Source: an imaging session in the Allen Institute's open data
# One familiar picture in eight winds up the VIP cells of a patch of visual cortex

Most sensory responses fade when a stimulus is repeated. In one small patch of a mouse's primary visual cortex, a group of inhibitory neurons did the opposite, and did so clearly for just one picture. Of eight photographs that the mouse knew well, seven usually left these cells fairly quiet. The eighth did little on its first flash. Over the next seven seconds of repeats the cells' activity nearly tripled, and about half the time it went on to a collective burst.

The same cells held a second surprise. When an hour of flashing pictures ended, they switched on within two seconds and stayed on for minutes, in front of a grey screen that had barely moved them before the task. Running, their best-known driver, explained neither effect.

## The cells and the experiment

The neurons are VIP interneurons, named for the vasoactive intestinal peptide they make. Other work has shown that they inhibit somatostatin interneurons, which in turn inhibit the excitatory pyramidal cells. Active VIP cells therefore tend to release a brake on the cortex. Somatostatin cells also inhibit VIP cells, so the two types form a seesaw. VIP cells are excited by acetylcholine and typically become more active during locomotion (Pakan and colleagues, eLife, 2016). They respond to faint gratings, while strong gratings suppress many of them and drive somatostatin cells instead (Millman and colleagues, eLife, 2020).

In this Allen Institute session, 18 VIP cells were imaged 175 µm deep, in layer 2/3, across a field about 0.4 mm wide. They carried the calcium indicator GCaMP6f. Activity is given here as percent fluorescence above each cell's resting level, averaged over all 18 cells unless stated otherwise. A quiet cell reads about 1–2%. The resting level includes background glow, so dim cells are understated, and two bright cells supply about 40% of the average during the task.

The mouse, a four-month-old female free to run on a disc, saw a picture for a quarter of a second every three quarters of a second, with grey in between. One picture repeated, typically 13 times, and then another took over; each such series is called a block below. Licking at the change earned water. Occasionally a flash was left out. She had seen these pictures in 13 earlier sessions. Five minutes of grey came before and after the hour-long task, and ten showings of a 30-second film ended the session.

She ran a great deal and performed poorly. In the first 20 minutes she licked at 33 of 46 changes, but also at 5 of 7 test moments with no change. Over the next half-hour she answered 29 of 147 changes and none of 20 test moments. In the last ten minutes she answered none of 59 changes.

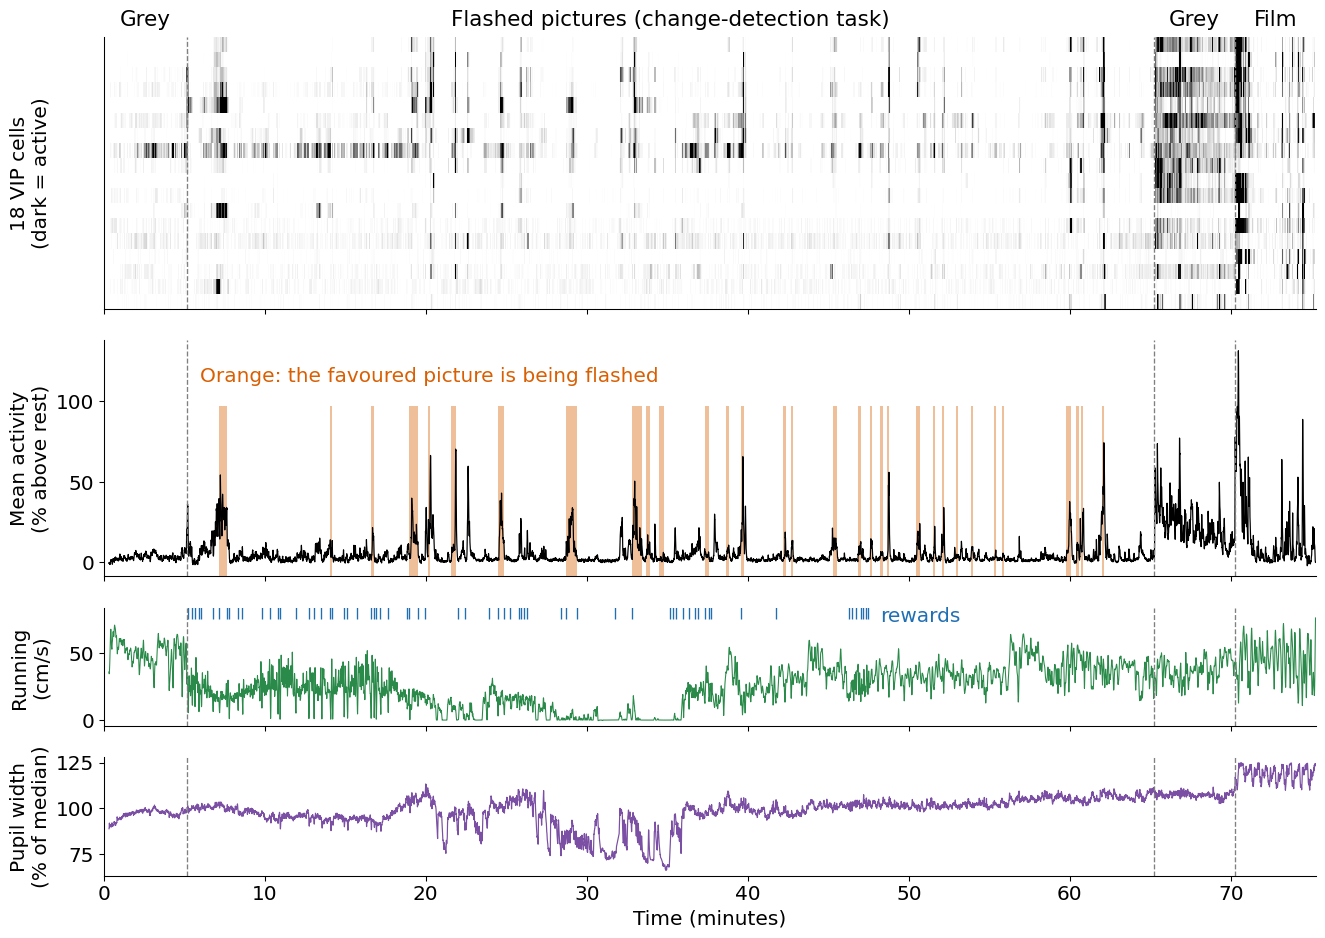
The overview shows the cells mostly quiet during the task, with brief joint eruptions that often fall on the orange bands marking one picture. Their most sustained activity comes after the task is over.

## 1. Neighbouring VIP cells share a favourite picture

Fifteen of the 18 cells were most active during the same picture, each more selectively than expected if pictures were assigned to blocks at random. From the third flash onward, activity averaged 13.5% during the 32 blocks of this favoured picture and 3.7% during the other 226 blocks. The runner-up reached 6.0% and the weakest picture 2.2%. Thirteen cells chose the favourite independently in two interleaved halves of the data, and the advantage stayed above threefold without the two most active cells.

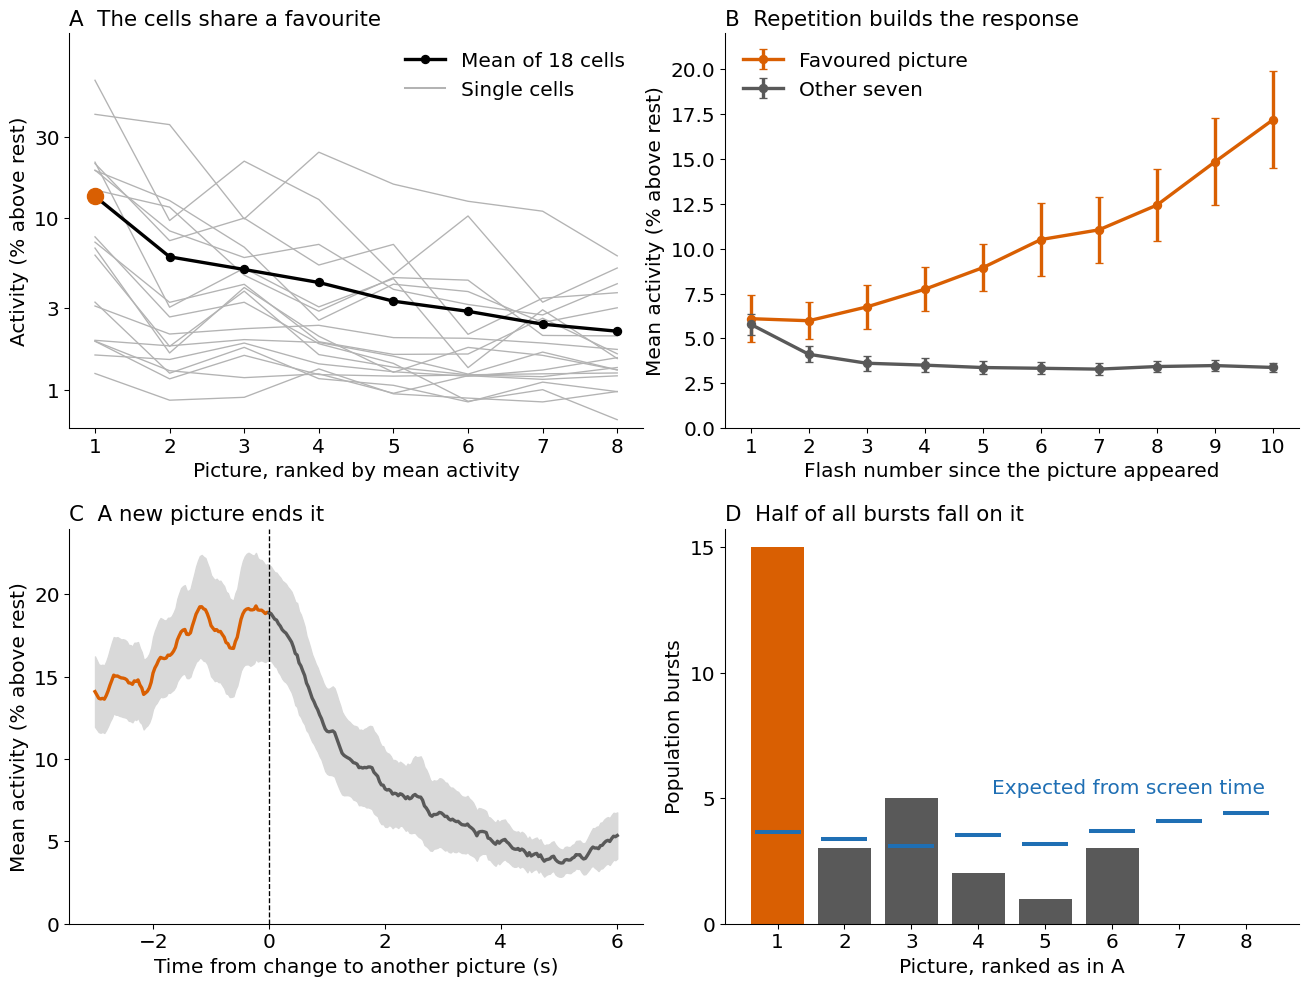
Panel A shows the shared preference on a logarithmic scale; bars and shading in the other panels are standard errors. The picture did not seem to act by exciting the mouse. Running speed (26 cm/s), pupil width and gaze position were no different from those during other pictures. Its advantage was about fourfold whether she stood still, moved slowly or ran fast. It was just as large in the last quarter of an hour, when she earned no rewards.

The preference was not entirely fixed. The favourite held its strength across the two half-hours, at 14.6% and 12.8%. Another picture rivalled it in many cells early on, thanks to a handful of strong blocks, and then fell from 10.8% to 2.2%. Adaptation over the hour may therefore be specific to a picture, although the mouse's faster running later on and a slow shift of focus could also contribute.

Neighbouring cells look at overlapping parts of the screen, and VIP cells are known to be weakly tuned. The likeliest explanation is that the favoured picture places something there that suits them all. A region of low contrast, too weak to recruit somatostatin cells, would fit earlier work. That is a guess, because the pictures themselves were not available to inspect. A patch elsewhere in the visual map might well favour another picture.

## 2. The response grows with repetition

On its first flash the favoured picture barely stood out: 6.1% against 5.8% for the rest, both mostly left over from the preceding picture. By the tenth flash activity had reached 17.2%, while for the other pictures it had settled to 3.4% (panel B). Beyond ten flashes it stayed at about 17–21%. Flashes eight to ten exceeded flashes one to three in 30 of the 32 blocks, and 12 cells showed the growth individually. Only the runner-up showed a hint of the same, rising from 4% to 6% in blocks that did not follow the favourite.

The growth was not recovery from licking. It appeared in all 18 favoured blocks that had no licks in those first ten flashes, at a steady speed of 33–34 cm/s. Nor does it look like simple accumulation of a slow calcium signal, in which every flash would add the same amount. In the five cells that followed each flash, the step added by a single flash grew from 2.1 to 5.6 percentage points. The indicator does exaggerate high firing rates, so the growth in spikes may be smaller than the growth in light.

Once another picture took over, activity halved in about 1.6 seconds (panel C). This fading tail accounts for most of the early decline under the other pictures in panel B, and for what might look like a general suppression by unanswered picture changes. Such changes lowered activity by 9.7 points when they ended the favourite, but by only 0.4 points when the favourite was not involved.

VIP cells are known to sensitize during ten seconds of continuous visual stimulation, while most somatostatin cells weaken (Heintz and colleagues, Nature Communications, 2022). Here a similar rise carried across half-second blanks and depended on the picture. A plausible mechanism is a slowly tipping seesaw: inhibition onto the VIP cells fades with repetition, they fire more, and they further suppress its source.

## 3. The build-up often ends in a collective burst

The cells produced 29 bursts during the task, counted as distinct peaks of mean activity above 20%. A typical burst lasted 3.9 seconds at half height and recruited about half the cells, with the two bright ones supplying half its signal. At least half the cells were active together for 1.6% of the task, which never happened when their records were shifted in time against one another.

The favoured picture occupied 13% of the task but hosted 15 of the 29 bursts (panel D; p < 0.001 against reshuffled pictures). These 15 began at a median of the tenth flash and rarely before the fifth. Four bursts began during the gap left by an omitted flash, where about one would be expected. Cells joined a burst in no reproducible order.

Bursts brought no consistent change in running speed and no extra brain motion. The pupil hardly changed, widening by a median of 0.5%, although a few bursts came with clear dilations. Most therefore look more like local events than like surges of whole-animal arousal. Positive feedback through the seesaw could turn a gradual rise into an eruption, but a shared input from elsewhere could do the same.

The build-up brought no evident benefit to the mouse. She answered 8 of the 32 changes that ended the favoured picture, the same 25% as for all the others.

## 4. The cells share a preference but keep different time

Ten cells followed the rhythm of the flashes, and nine of these fell into clear timing patterns.

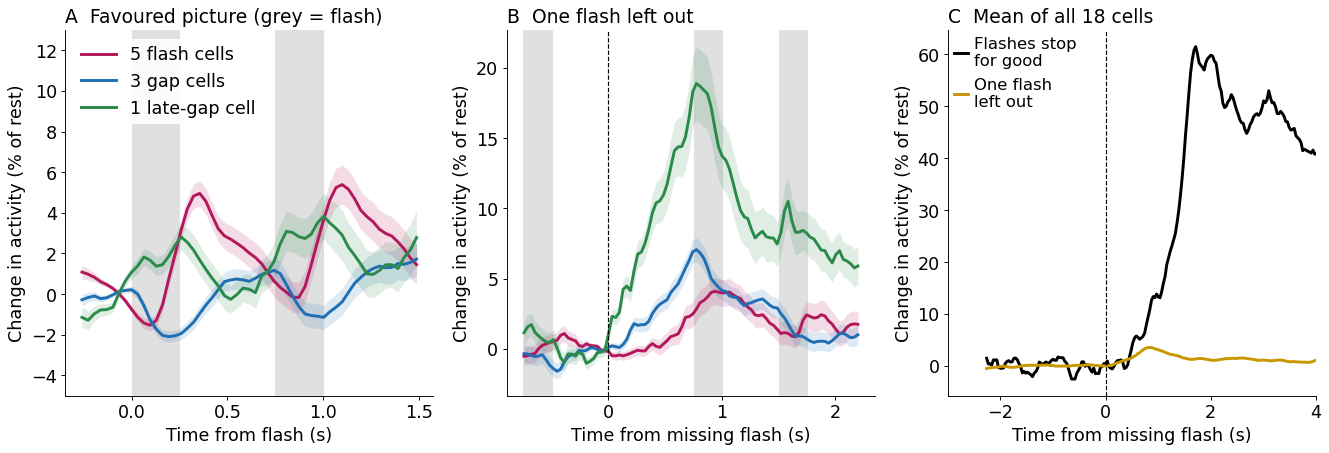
Five "flash cells" began to rise about 0.1 seconds after the favoured picture appeared and peaked at 0.32–0.36 seconds (panel A). Three "gap cells" dipped during the flash and climbed through the grey interval, peaking at about 0.7 seconds, just before the next one. A single "late-gap cell" rose most steeply at the very end of the interval and stayed up through the next flash. Flash cells and gap cells kept their timing in both halves of the hour. Averaged over all pictures the rhythms cancelled, leaving no detectable beat, but the population did pulse with the favourite.

Leaving out a flash raised activity in 13 of the 18 cells, in about ten of them before the next picture arrived. Across 161 omissions, the population mean climbed by 3.6 points, peaked at 0.8 seconds as the pictures resumed, and then fell. The cells rose in sequence (panel B). The late-gap cell reached half its peak at 0.36 seconds and climbed 19 points in all. Gap cells reached half their peak at 0.45–0.55 seconds and flash cells at 0.55–0.8 seconds, so the slowest may be answering the picture's return. The order of the 13 responsive cells repeated between alternate omissions (rank correlation 0.80).

The omission response outlasted the mouse's interest in the task. During brisk running its median was 2.2 points in the first 20 minutes and 2.5 in the last 20; including slower, lick-interrupted running lowers the early figure to 1.3. When she stood still the median was about 0.6 points, though a few responses were large.

Ramps between familiar pictures and during omissions are the standard VIP result in this task (Garrett and colleagues, eLife, 2020). Here the ramp between ordinary flashes was clear in only a few cells. The simplest account is that each flash delivers both excitation and inhibition, in proportions that differ between cells. Gap cells would then mostly show recovery from the inhibition, and so lead when a flash fails to arrive.

## 5. When the flashes stop for good, the cells stay on for minutes

The end of the task is an omission that never ends. Activity began to climb much as it did for any missing flash, but nothing arrived to cut it short. At 1.7 seconds it stood about 60 points higher, roughly 17 times the usual omission response (panel C above). The cells with the largest omission responses also showed the largest lasting rise (rank correlation 0.88). Activity under the favoured picture predicted that rise almost as well (0.84), so the link partly reflects which cells give large signals in general.

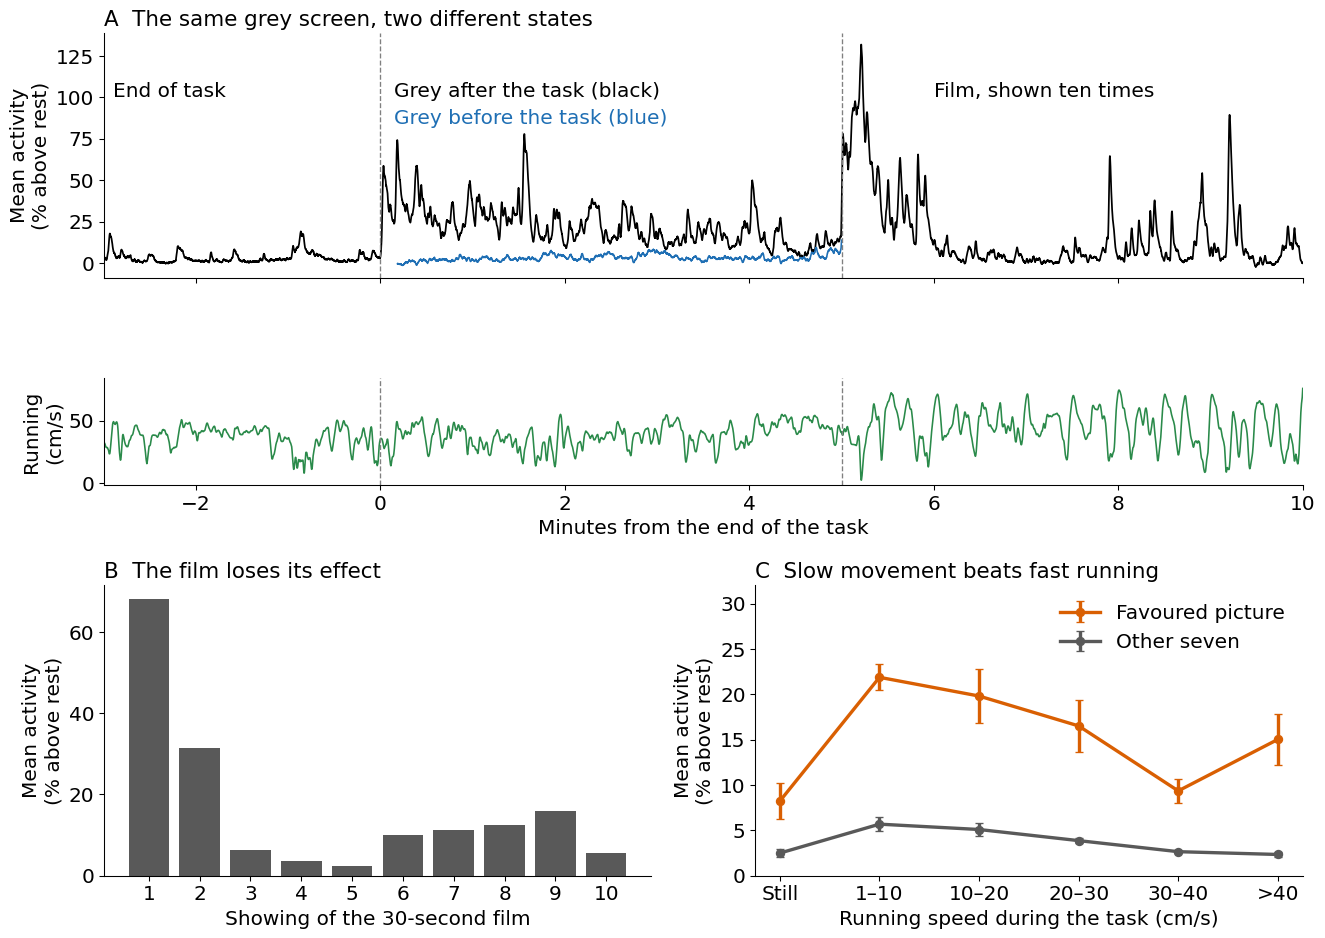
Activity averaged 32% in the first minute of grey and was still 14% in the fifth (panel A). Over the whole five minutes it was 22%, against 6% in the last five minutes of the task. In 14 cells this step was larger than any rise between successive five-minute stretches of the task. The mouse's outward state hardly changed: she averaged 38 cm/s on both sides of the transition, and her pupil differed by 1%.

Grey alone does not explain it, because the grey screen before the task produced only 3%. That comparison is less clean, since she ran faster then, her pupil was 10% narrower and the focus drifted in between. Still, the nine cells that dimmed over the session rose from 4% to 24%, much like the nine that brightened, which rose from 2% to 20%.

The omission response may thus be the opening moment of a far larger and slower process. Electrical recordings in this task likewise suggest that visual cortex ramps on through an omission, without marking the missing picture as an event (Nitzan and Buzsáki, Science Advances, 2025). One guess is that an hour of repeated suppression makes VIP cells more excitable, or tires their inhibitors, so that they rebound when it ends. Alternatively, the cells may report that a long-standing pattern has broken. The transition happened only once, so it cannot decide between these ideas.

## 6. A film drives the cells hardest, for about a minute

The film raised activity within about 0.2 seconds. Thirteen seconds in came the highest peak of the experiment, 132%, just as the mouse stopped dead and her pupil widened. Mean activity was 68% on the first showing, 31% on the second and 6% on the third (panel B). It then varied between 2% and 16%, with occasional bursts, the largest again at sharp slowdowns. Sixteen cells were at their most active on the first showing. One cell that never exceeded 15% during the task reached 137% during the film, so silence in the task did not mean that a cell was unresponsive.

The pupil was about 11% wider during the film than during the preceding grey, but its average stayed within about 2% across showings, and mean speed stayed between 39 and 48 cm/s. Neither points to falling arousal as the cause of the collapse, although the pupil also responds to light. The later showings kept a weak repeatable pattern (correlation 0.26 between showings). The mouse's running followed the film much more faithfully (0.71), so that remnant cannot be credited to vision alone.

Repetition thus had opposite effects in the same cells. A picture repeated over seconds gained strength, while a film repeated over minutes lost about nine tenths of its effect. VIP cells are known to be driven by novel pictures and suppressed by familiar ones (Garrett and colleagues, 2020). This mouse had probably seen the film on earlier imaging days, so what counted may have been its difference from the recent past. The first showing also landed on cells still raised by the end of the task, which may have amplified it.

## 7. Moving helps, but running faster does not

The cells did show the familiar link to locomotion. At starts after a few seconds of rest, activity rose by 2–3 points, with up to six cells rising reliably and one falling slightly. At abrupt stops it fell by 2.4 points, but over 90% of these came with licks, so halting and licking cannot be told apart. It fell by 2.5 points after rewarded changes, when the mouse stopped to drink. Reward excites most VIP cells during early learning of an auditory task (Szadai and colleagues, eLife, 2022), but no lasting excitation of that kind appeared in this long-trained animal.

Speed, however, did not act as a simple dial (panel C). With the favoured picture set aside, activity was 2.5% at rest, 5.3% during movement at 1–20 cm/s and 2.5% again above 30 cm/s. Slow movement beat fast running in each third of the task, and whether or not she had just stopped. At least five cells were reliably more active in slow movement than at rest.

Individual cells differed. One gap cell behaved almost like a movement switch, reading 0.6% at rest, 8% in slow movement and 4% in fast running. Another went from 14% to 34% and then down to 7%. That cell supplied about half of the population's decline at high speed. Rest came mostly in the middle of the session and fast running late; allowing for time and picture, the other 17 cells together showed no reliable decline. One guess is that they receive a movement signal, perhaps acetylcholine, that saturates at a walk.

## What this patch suggests

These are 18 cells in one mouse, and neither their somatostatin partners nor the pyramidal cells were recorded. The tissue also slid about 35 µm sideways and changed focus, which makes comparisons across the hour less certain than those across seconds.

Within those limits, the cells depended more on recent visual history than on how fast the animal ran. They built up to one picture over seconds, lost most of their response to a film within a minute, and carried the end of the task for at least five minutes. If they release the cortical brake as VIP cells do elsewhere, that release is not uniform across familiar scenes. It depends on which picture is showing and on how long it has been repeating.

